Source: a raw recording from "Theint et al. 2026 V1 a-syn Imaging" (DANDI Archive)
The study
Lewy body dementias involve alpha-synuclein aggregates in cortical neurons and impaired visual perception. The authors injected primary visual cortex (V1) of Thy1-jRGECO1a mice with alpha-synuclein pre-formed fibrils, which seed aggregates, or a control solution, and imaged the awake mice through a cranial window over the following months, at rest and during visual stimulation.

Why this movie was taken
It is one of many recordings collected to measure neuronal activity; nobody chose it for what it shows, so it may be uneventful. Mouse 594, awake and head-fixed, faces a black screen 2 months after injection; the file does not say which injection. Two-photon imaging, upper layers of V1. The red calcium indicator jRGECO1a brightens in neurons and their processes when they fire; it does not report aggregates. Left: fluorescence. Right: rise above baseline (dF/F, 0 to +60%) in the same field, where faint flickering grain is photon noise. Pixels 1.1 µm; 150 frames, 0.4 s apart, each averaging four raw frames, so fast events are blurred. This is a 59.6 s excerpt of a longer recording. Frames were rigidly aligned; motion in depth and bleaching are uncorrected.

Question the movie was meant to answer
Without a visual stimulus, which cells or processes, if any, change in brightness, when, and are the changes isolated or shared across the field?

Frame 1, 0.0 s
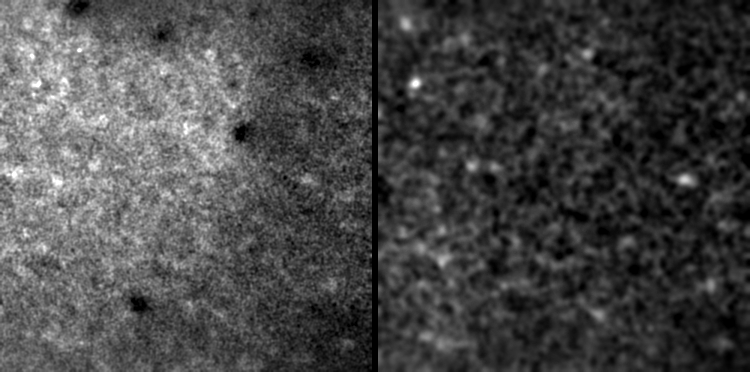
The tissue is upper-layer V1 of an awake mouse: neuronal cell bodies packed in a felt of dendrites and axons and threaded by blood vessels. Ring outlines roughly 10–15 µm across are probably somata whose nuclei lack the indicator. In Thy1 lines the indicator is carried mainly by excitatory pyramidal neurons. When such a cell spikes, calcium enters through voltage-gated channels, binds jRGECO1a and brightens it. In V1 of other Thy1-jRGECO1a mice, under anaesthesia, the signal halves within 0.11–0.18 s after a response (PMC6181368). That is shorter than one frame here, so a site bright for several frames is probably still firing. The few round dark gaps are probably vessels, which contain no indicator. Neuropil gives most of the glow; its brighter side may reflect expression, depth or optical access, because dF/F compares each place only with itself.

With a black screen, V1 is driven by internal inputs such as recurrent, thalamic and arousal-related activity. The recording asks whether that spontaneous activity is isolated or shared; it cannot show aggregates, and this mouse's injection is unknown.

At this moment activity is sparse. One compact spot stands out strongly, another lies far across the field, and a weaker pair sits between them, over neuropil about 10% above its baseline. Spots are typically 7–11 µm wide, which fits somata better than single thin dendrites. One frame cannot tell whether they are rising, decaying or firing together.

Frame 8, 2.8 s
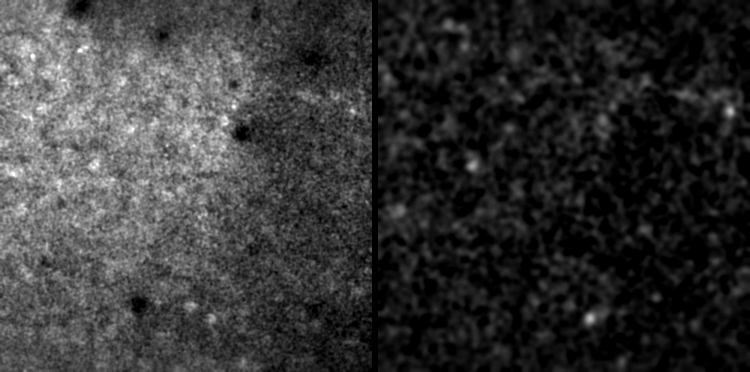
V1 keeps firing sparsely, with individual sites taking turns. The strongest site at the start is weaker but still visible at 0.4 s and gone by 0.8 s; the far one is already faint at 0.4 s. With an indicator this fast, the slower fade probably means the first cell's firing tapered off. At 0.4 s three other sites on the brighter side peak, two of them already visible at 0.0 s, and a separate pair flares at 2.0 s and is fading by 2.4 s.

Three sites return or persist. One, low in the field beyond the bottom vessel, is bright at 0.8 and 1.6 s, near baseline at 2.4 s, and bright again now. A site near the dimmer edge fires at 2.0 s and again at 2.8 s. The stronger member of the early weak pair climbs again from 2.0 s without its neighbour, so the two are probably not one cell. Recurrence at a fixed place argues for real calcium transients, probably repeated spikes or short bursts, rather than photon noise.

The neuropil is about 6% dimmer than at the start on both sides. It rebounded briefly at 1.2 s, so bleaching alone cannot explain it; lower shared input or an optical change across the field could.

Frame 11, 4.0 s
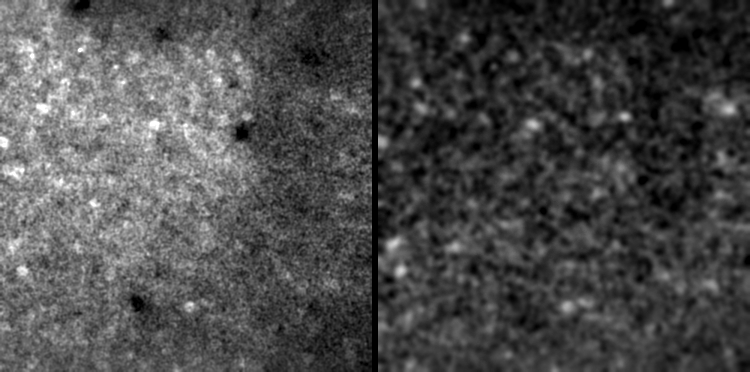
V1 moves from isolated firing toward a rise shared across the field. Neuropil dF/F lifts broadly at 3.6 s and further at 4.0 s, about 8% above its level at 2.8 s, on both the brighter and dimmer sides, which bleaching cannot produce. Because neuropil pools calcium from many dendrites and axons, common recurrent or arousal-related input probably contributes. In other studies V1 neuropil signals are strongly coherent over at least 200 µm (PMC5519560). Cell bodies and vessels keep their contrast through the rise, so refocusing is a poor explanation; a uniform change in excitation light remains possible.

Individual sites still keep their own timing. The recurring low site and the climbing mid-field site both fade after 2.8 s. A site beside the central vessel flares abruptly at 3.6 s and is weaker but still visible at 4.0 s, as tapering firing would be. Another toward the bottom vessel builds from 3.2 to 3.6 s, then is gone by 4.0 s, as expected of this fast indicator once spiking stops. New sites appear at 4.0 s, while one near the field's dimmer edge stays active throughout, suggesting sustained or repeated firing.

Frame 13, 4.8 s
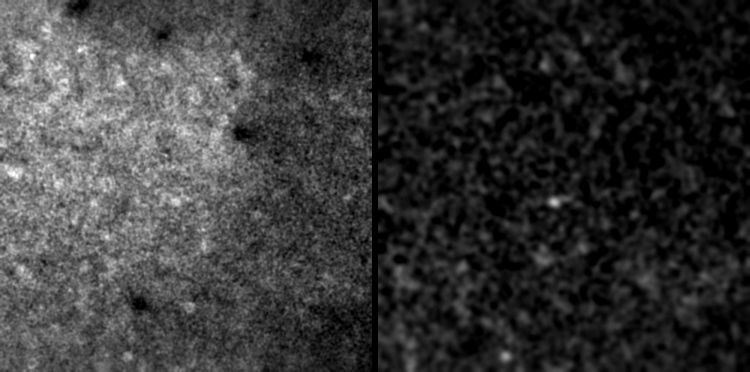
The field-wide rise in V1 collapses: neuropil dF/F eases at 4.4 s and by 4.8 s has lost about 7%, back to roughly the level before the rise. Fading shared input probably contributes. Cell bodies and vessels stay as sharp as before while both sides dim together, so loss of focus is unlikely, although an optical change across the whole field cannot be excluded.

Individual sites fall at different times. The site near the dimmer edge, active throughout until 4.0 s, is almost gone at 4.4 s. A lower site on the brighter side remains strong at 4.4 s, then drops sharply within one frame. That is what this indicator should do when spiking stops, because its signal halves well within a frame.

Against this decline, one small mid-field site, faint at 4.4 s, becomes the strongest at 4.8 s, and another brightens below the bottom vessel. Both are probably isolated transients in single cells.

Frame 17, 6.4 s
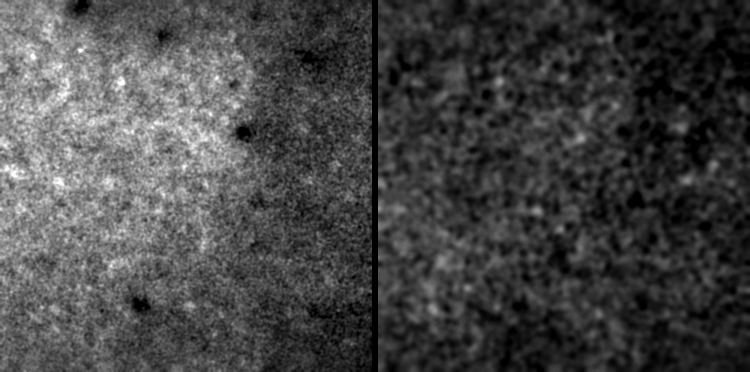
V1 returns to brief, local firing in small groups, while the neuropil level swings too quickly to be read as a steady shared state. The mid-field site that was strongest at 4.8 s is gone by 5.2 s, when a different site below the central vessel brightens. At 5.6 s three places flare together: one near the upper vessels, a spot beside the small vessel above the central one, and a compact site above the bottom vessel.

The first two vanish by 6.0 s, but the site above the bottom vessel stays bright while the neuropil around it dims, then fades by 6.4 s. Persistence against that drop favours a real calcium transient, and two frames of brightness suggest firing that lasted several hundred milliseconds.

Neuropil dF/F rises at 5.6 s, falls at 6.0 s and rises again at 6.4 s, by 3–5% each time and on both sides. Steps this fast are within reach of the indicator, so brief shared input is possible. The vessels do not measurably change outline with the steps, which gives no support to movement in depth.

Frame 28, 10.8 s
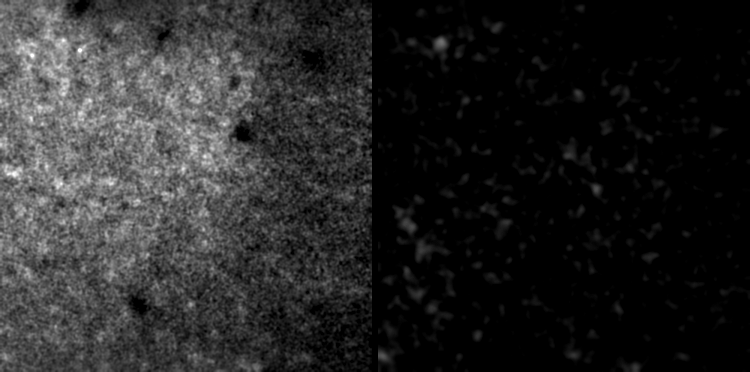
V1 produces its strongest group activity so far and then its brightest neuropil, before the whole field dims. Firing starts at 6.8 s in a site low in the field and in the one above the bottom vessel. At 7.2 s about a dozen sites are active at once, including a strong one beside the central vessel, while neuropil dF/F is low, so a general lift cannot explain them. Chance overlap of independent sites rarely gives so many, which points to a shared input. The central site stays bright to 8.4 s, as repeated spiking would; at 8.8 s a neighbour farther from that vessel takes over.

Neuropil climbs to its highest level so far from 8.0 to 8.8 s, just after the group burst, so shared activity is a reasonable cause. Fine structure is slightly softer in this period, so the animal may also have moved. Two sites beyond the bottom vessel flare at 8.0 s; the stronger is quiet at 8.8 and 9.2 s, then returns at 10.0 s as a very bright site flares near the brighter edge.

By 10.8 s neuropil falls by 8% in one frame, below baseline almost everywhere. Cell bodies and vessels keep their contrast, so lost shared input or a uniform optical change explains this better than defocus.

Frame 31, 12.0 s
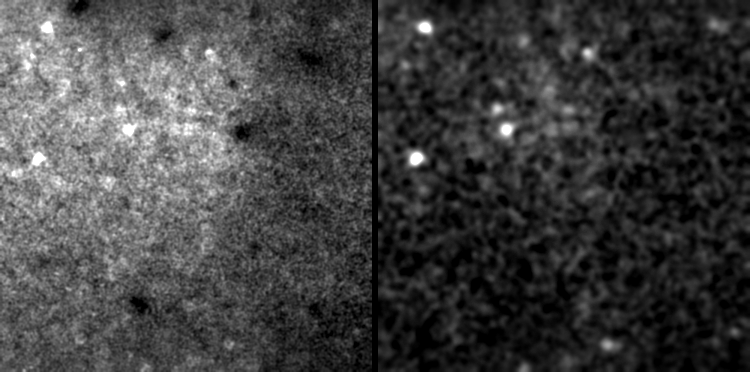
V1 comes out of the dimming with a compact cluster of strong responses. The dimming holds at 11.2 s, when dF/F sits near or below baseline almost everywhere. At 11.6 s neuropil partly recovers and one compact mid-field site flares. It is still bright at 12.0 s, when two equally strong sites appear nearer the brighter edge, both faint or absent one frame earlier. Weaker sites, including a close neighbour of the first and one near the upper small vessels, brighten as well. Fewer cells take part than in the burst at 7.2 s.

These spots stand far above the neuropil and start at staggered times, which suggests separate neurons firing short bursts, perhaps sharing an input. In other studies running shifts the brain by up to about 5 µm in depth (PMC7318612), but somata about 10 µm across change little with such shifts, and no site darkens as these brighten. Refocusing is therefore an unlikely source. The background recovers by about 10% without any change in the sharpness of cells or vessels, so returning shared input is a fair explanation, with a uniform optical change as the alternative.

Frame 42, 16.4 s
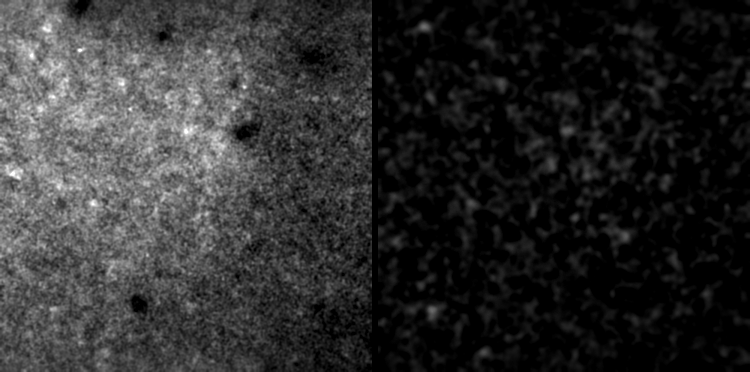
V1's cluster holds through 12.4 s, then ends quickly, and firing returns to scattered sites. The three strong sites have fallen steeply by 12.8 s. Two leave a faint trace in place, as expected if firing stopped and calcium was being cleared. A weaker site near the upper small vessels outlasts them and brightens at 12.8 s. It is quiet from 13.2 to 14.4 s, then flares again at 14.8 s, which favours separate transients.

Neuropil lifts modestly at 13.6 s, mostly on the brighter side, while a site in the dimmer side fires. At 14.8 s several separated sites stand out while the neuropil is lower. At least four of them, beside the central vessel, beside the small vessel above it, above the bottom vessel and low in the field, had fired earlier at the same places, so these are probably the same cells recruited again, perhaps by a common input. All have faded by 15.6 s.

At 16.4 s neuropil dF/F drops to or below baseline across the field, with cells and vessels as sharp as before, so this is not simple loss of focus. A structure at the brighter edge stays bright with little dF/F, so high resting fluorescence probably explains it.

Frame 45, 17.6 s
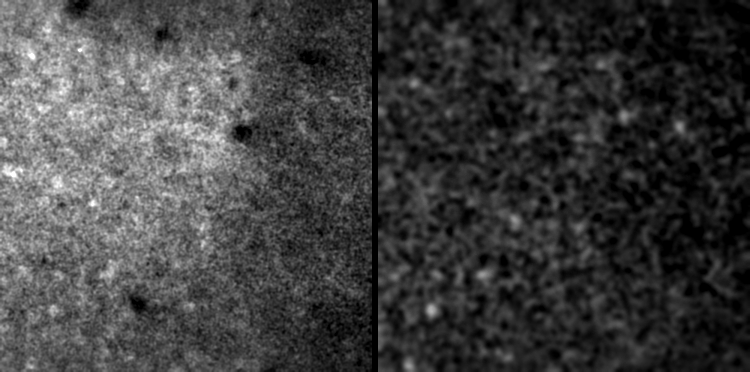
V1 recovers from the dimming while a few neurons fire locally. Neuropil stays low at 16.8 s, then dF/F rises across both the brighter and dimmer sides at 17.2 and 17.6 s. Cells and vessels do not change in sharpness as this happens, so renewed shared input is a fair explanation, although a uniform optical change is possible.

One compact site to the brighter side of the bottom vessel has been visible since 16.0 s, stays so through the low phase and is clear at 17.6 s. Because the indicator's signal halves well within one frame, brightness lasting about 1.6 s means this cell probably kept spiking.

Other sites keep separate timing: one above the bottom vessel flares at 17.2 s and is gone by 17.6 s, while a weaker neighbour persists. At 17.6 s new spots appear mid-field, beside the central vessel and farther into the dimmer side. They are modest and probably isolated transients.

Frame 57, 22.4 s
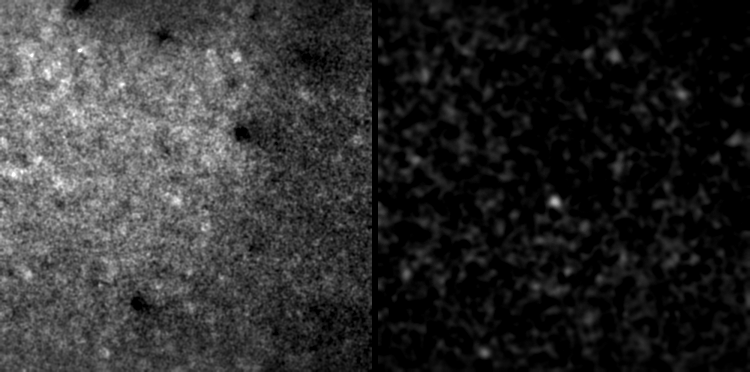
V1 falls almost quiet, then returns to brief firing by single sites that take turns. By 18.4 s neuropil dF/F has dropped and the site beside the bottom vessel that had endured is gone; at 19.2 s no site stands clearly above the noise. At 20.0 s neuropil lifts and several weak sites appear together on the brighter side, possibly through shared input, but most have faded by 20.8 s, when a different site above the bottom vessel is active.

Two strong responses follow, one after the other. At 21.2 s a site near the brighter edge flares for a single frame. At 21.6 s one of the sites from 20.0 s, near baseline in between, returns with similar strength, is weaker at 22.0 s and is gone by 22.4 s. Recurrence in one place favours separate transients, the second probably a larger burst. At 22.0 s a mid-field site starts, and it strengthens at 22.4 s.

A dimmer-side site is visible from 21.6 to 22.4 s and peaks at 22.0 s while neuropil falls, so it reports its own firing rather than the background. The neuropil swings of a few percent leave cells and vessels equally sharp, which does not support depth movement.

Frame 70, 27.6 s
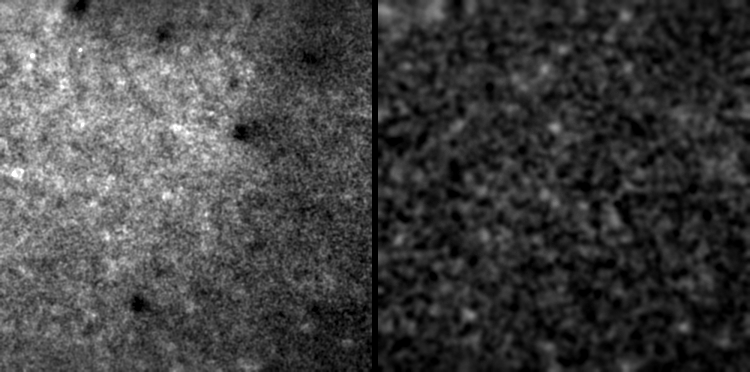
V1 stays nearly quiet for about four seconds, then brightens across the whole field in the last frame. The mid-field site active at 22.4 s is gone by 23.2 s, as a brief transient would be. One site near the upper edge on the dimmer side flares at 24.0 s, and at 24.8 s none stands clearly above the noise.

Local firing resumes weakly from 25.2 s. At 26.8 s a compact site in the upper part of the brighter side becomes strong just as neuropil dF/F falls very low, so a general lift cannot explain it. It is still strong at 27.2 s, joined by a second site, and fades at 27.6 s, so it probably reports firing by one cell for nearly a second.

By 27.6 s neuropil has risen by about 12% in one frame on both sides, with only modest spots above it. Shared recurrent or arousal-related input could do this, since the indicator responds within a frame. Cells and vessels keep their contrast, so refocusing is unlikely; a uniform change in excitation light cannot be excluded.

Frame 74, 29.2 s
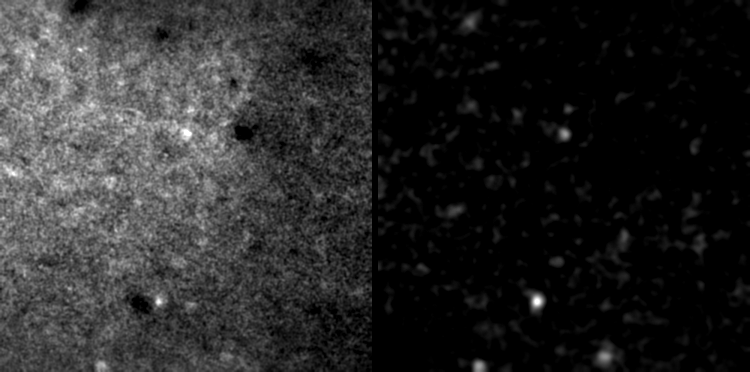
V1 produces two strong local responses together as its background dims. A mid-field site flares at 28.0 s and is gone by 28.4 s, when only weak spots remain. At 28.8 s one site on the brighter side of the central vessel and another against the bottom vessel jump from near baseline within a frame. Their contrast with falling neuropil fits short bursts in two cells, perhaps driven by a common input. The central one lies where a site also fired from 7.2 to 8.4 s and at 14.8 s, so it is probably the same cell firing again.

By 29.2 s the central site has faded but not vanished, while the bottom one stays as bright, suggesting that its spiking continues. Two weaker sites near the lower edge are also visible.

Neuropil now sits near or below baseline almost everywhere. Fine structure is slightly softer from 28.0 s, as a small movement of the tissue would make it, but this softening is present at both high and low neuropil levels. Movement therefore does not account for the dimming, which fits lost shared input or an optical change at least as well.

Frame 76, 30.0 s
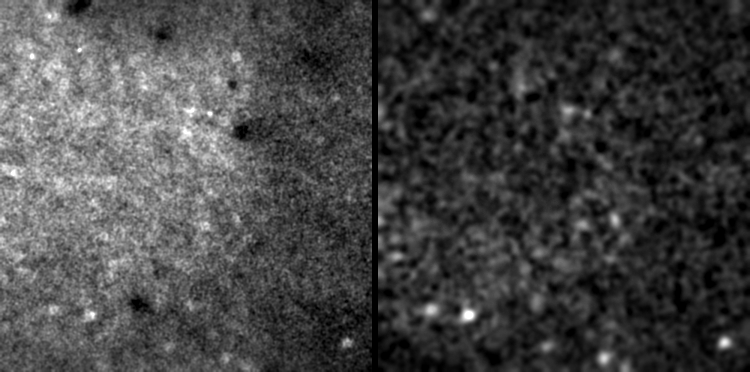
V1 hands firing from the pair beside the vessels to a new set of sites, all toward the lower edge. The bottom-vessel site weakens at 29.6 s and is nearly gone by 30.0 s, while the central one fades further. Because this indicator clears within a frame, a decline over about a second probably means firing that tapered off. A weak site near the lower edge instead strengthens at 29.6 s and persists at 30.0 s, so it probably kept spiking, while its neighbour along that edge fades.

At 30.0 s two sites on the brighter side of the bottom vessel and one far into the dimmer side jump from near baseline together. They may share an input, but a single frame cannot establish this.

Neuropil dF/F recovers on both sides in two steps, the second about 10%. The slight softening of fine structure continues through the recovery, so regained focus does not explain the lift. Renewed shared input fits, and the number of active sites rises with it, but an optical change remains possible.

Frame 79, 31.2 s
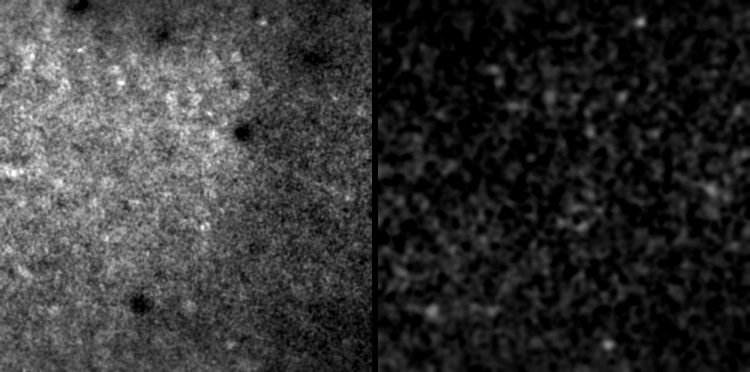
V1 loses the strong firing near its lower edge, fires a second group of sites across the whole field, and then dims. The stronger site beside the bottom vessel and the one far into the dimmer side fall sharply by 30.4 s but leave faint traces in place, as calcium clearance after firing stops would look.

Two neighbouring mid-height sites on the brighter side appear at 30.4 s and are gone by 30.8 s. At 30.8 s roughly eight to ten sites stand out together on both sides amid raised neuropil, the clearest near the upper edge of the dimmer side, in mid-field and in the upper brighter side. Their spread suggests a brief input shared by scattered cells.

At 31.2 s neuropil dF/F drops by about 7%. Vessels and the ring-like somata near the central vessel are no sharper than usual, so loss of focus is not indicated. Two sites, near the upper and lower edges, persist from 30.8 s, as continued firing would; the lower one is offset from the site active at 30.0 s, so it is probably a different cell.

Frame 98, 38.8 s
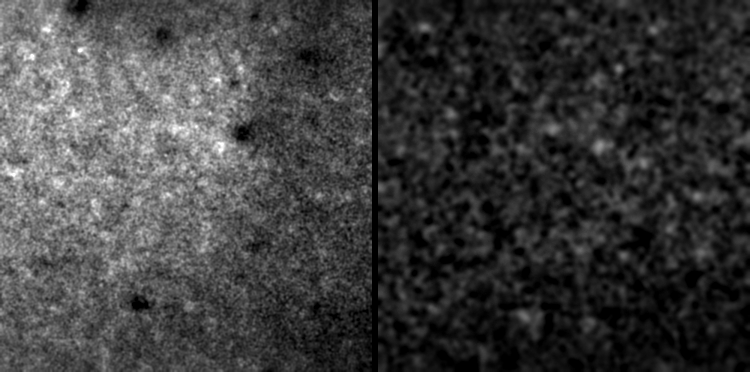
V1 fires one of its largest group bursts and then passes through several separate low phases. At 32.0 s about ten sites flare together, most of them in the upper brighter region, while neuropil stays low, so a general lift cannot explain them. Nearly all are gone by 32.4 s, when two other compact mid-field sites stand out. The switch within one frame fits a brief shared input to many cells, read out by a fast indicator.

Neuropil falls by 11% in one frame at 33.2 s and stays low at 33.6 s, when almost nothing exceeds baseline. It rebounds to a high level at 34.0–34.4 s, sinks again at 34.8–35.2 s and falls very low at 36.8 s, so this is a series of swings rather than one long quiet phase. Cells and vessels keep their contrast throughout. A site near the lower edge fires at 34.4, 35.6 and 38.0 s, which favours repeated transients in one cell.

At 37.6 s at least four sites in the upper brighter region flare together, one against the uppermost vessel, while the dimmer side stays low; the grouping suggests a local shared input. By 38.8 s neuropil lifts on both sides, so bleaching cannot explain the low phases, and modest patches rise beside the central and bottom vessels.

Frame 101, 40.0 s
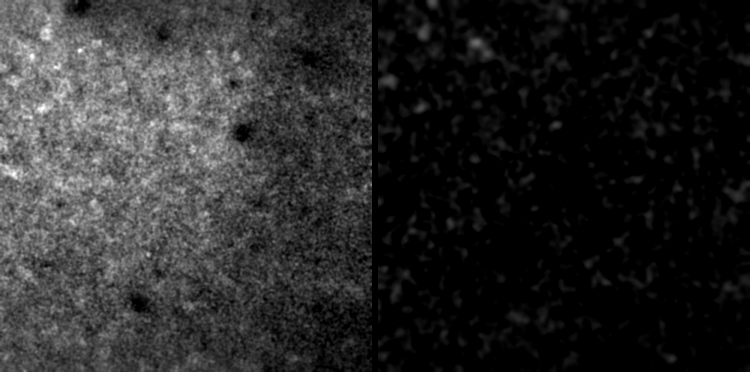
V1 fires a short cluster of local transients on its brighter side, then its background falls away again. The patch beside the central vessel fades at 39.2 s and is gone by 39.6 s, while a neighbouring mid-field site, visible at 39.2 s, strengthens at 39.6 s. Several separate sites then stand out with it, the strongest in the upper corner of the brighter side, although neuropil on the dimmer side is already falling. That contrast favours short bursts in separate cells, perhaps sharing a local input, over a general lift.

By 40.0 s most of the cluster is gone, but the corner site remains weakly in place, as calcium clearance would look, and another weak spot becomes visible nearby. Neuropil dF/F is near or below baseline almost everywhere, so the recovery at 38.8 s was brief. Vessels and cells look no sharper or softer than before, so loss of focus is not indicated; lost shared input or an optical change across the field could produce the fall.

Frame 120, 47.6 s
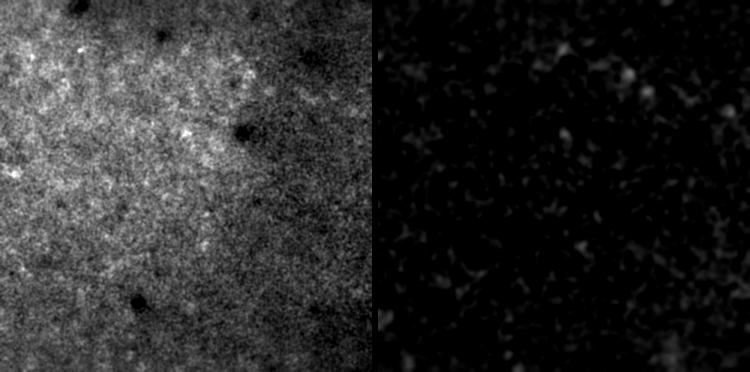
V1 swings between raised and dim background while a few neurons fire locally, most strongly late in the interval. Neuropil dF/F lifts at 41.2 s, more on the brighter side and with few discrete sites inside it, drops by 42.4 s, partly returns at 44.0 s with several modest spots, and nearly disappears at 44.8–45.2 s. Vessel outlines do not follow these phases beyond measurement noise, so the swings fit changing shared input or a uniform optical change better than movement in depth.

From 45.6 s local firing grows. A mid-field site in the upper brighter region leads, and a site beside the upper small vessel climbs over three frames to a very strong response at 46.4 s, with a weaker one beside the central vessel. The climb suggests a burst lasting about a second. At 46.8 s a different site at the brighter edge flares as strongly and fades by 47.2 s. By 47.6 s several weak sites, from the small vessel near the central one into the dimmer side, stand out against low neuropil. They probably report separate short bursts.

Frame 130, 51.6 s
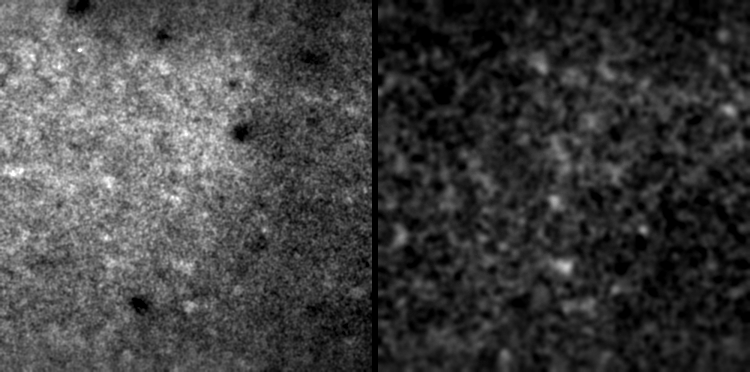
V1 passes through swings of background brightness while individual sites fire separately, and several of them fire more than once. Neuropil dF/F lifts on both sides at 48.4 and 48.8 s with few discrete sites above it, falls sharply by 49.6 s, partly returns by 50.8 s, dips at 51.2 s and recovers by 51.6 s. Cells and vessels keep their contrast through these changes, so movement in depth is not indicated; shared input or a uniform optical change could drive them.

Different brighter-side sites stand out at 49.6, 50.4 and 50.8 s, each brief, as short bursts would be. At 50.8 s a close pair flares at the dimmer edge. Its stronger member was weakly active at 47.6 s, lies where a site fired through 2.0–4.0 s, and is still visible at 51.2 and 51.6 s. With so fast an indicator, that persistence means continued firing rather than slow clearance. Another site near the same edge, lower down, flares at 51.2 s.

A site above the bottom vessel, weak at 48.4 s, returns more strongly at 51.6 s and probably fired again, though the rising background may add to its brightness.

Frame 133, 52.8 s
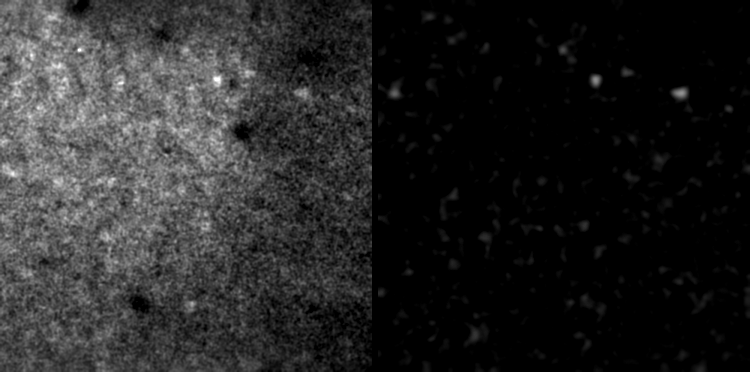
V1 fires three separate local responses, then hands activity to another set of sites as its background collapses. At 52.0 s, sites near the upper small vessel, above the bottom vessel on the brighter side, and on the bottom vessel's dimmer side rise together while neuropil dF/F eases, so a general lift cannot explain them. The last two also fired together at 7.2 and 14.8 s, so a common input may recruit both. The first two are lost by 52.4 s, but the third remains, weaker and in place, then disappears by 52.8 s. Because the indicator clears within a frame, that stepwise fall probably reports a longer burst.

The stronger site of the pair at the dimmer edge stays visible to 52.4 s and is faint at 52.8 s, about two seconds after its flare, which means it probably kept spiking.

At 52.8 s neuropil sits near or below baseline almost everywhere, yet one site beside the small vessel near the central one and another in the dimmer side jump up. Both are probably short bursts, and the second lies where a site fired at 13.6 and 22.0 s. No loss of sharpness accompanies the 7% fall, so defocus is unlikely.

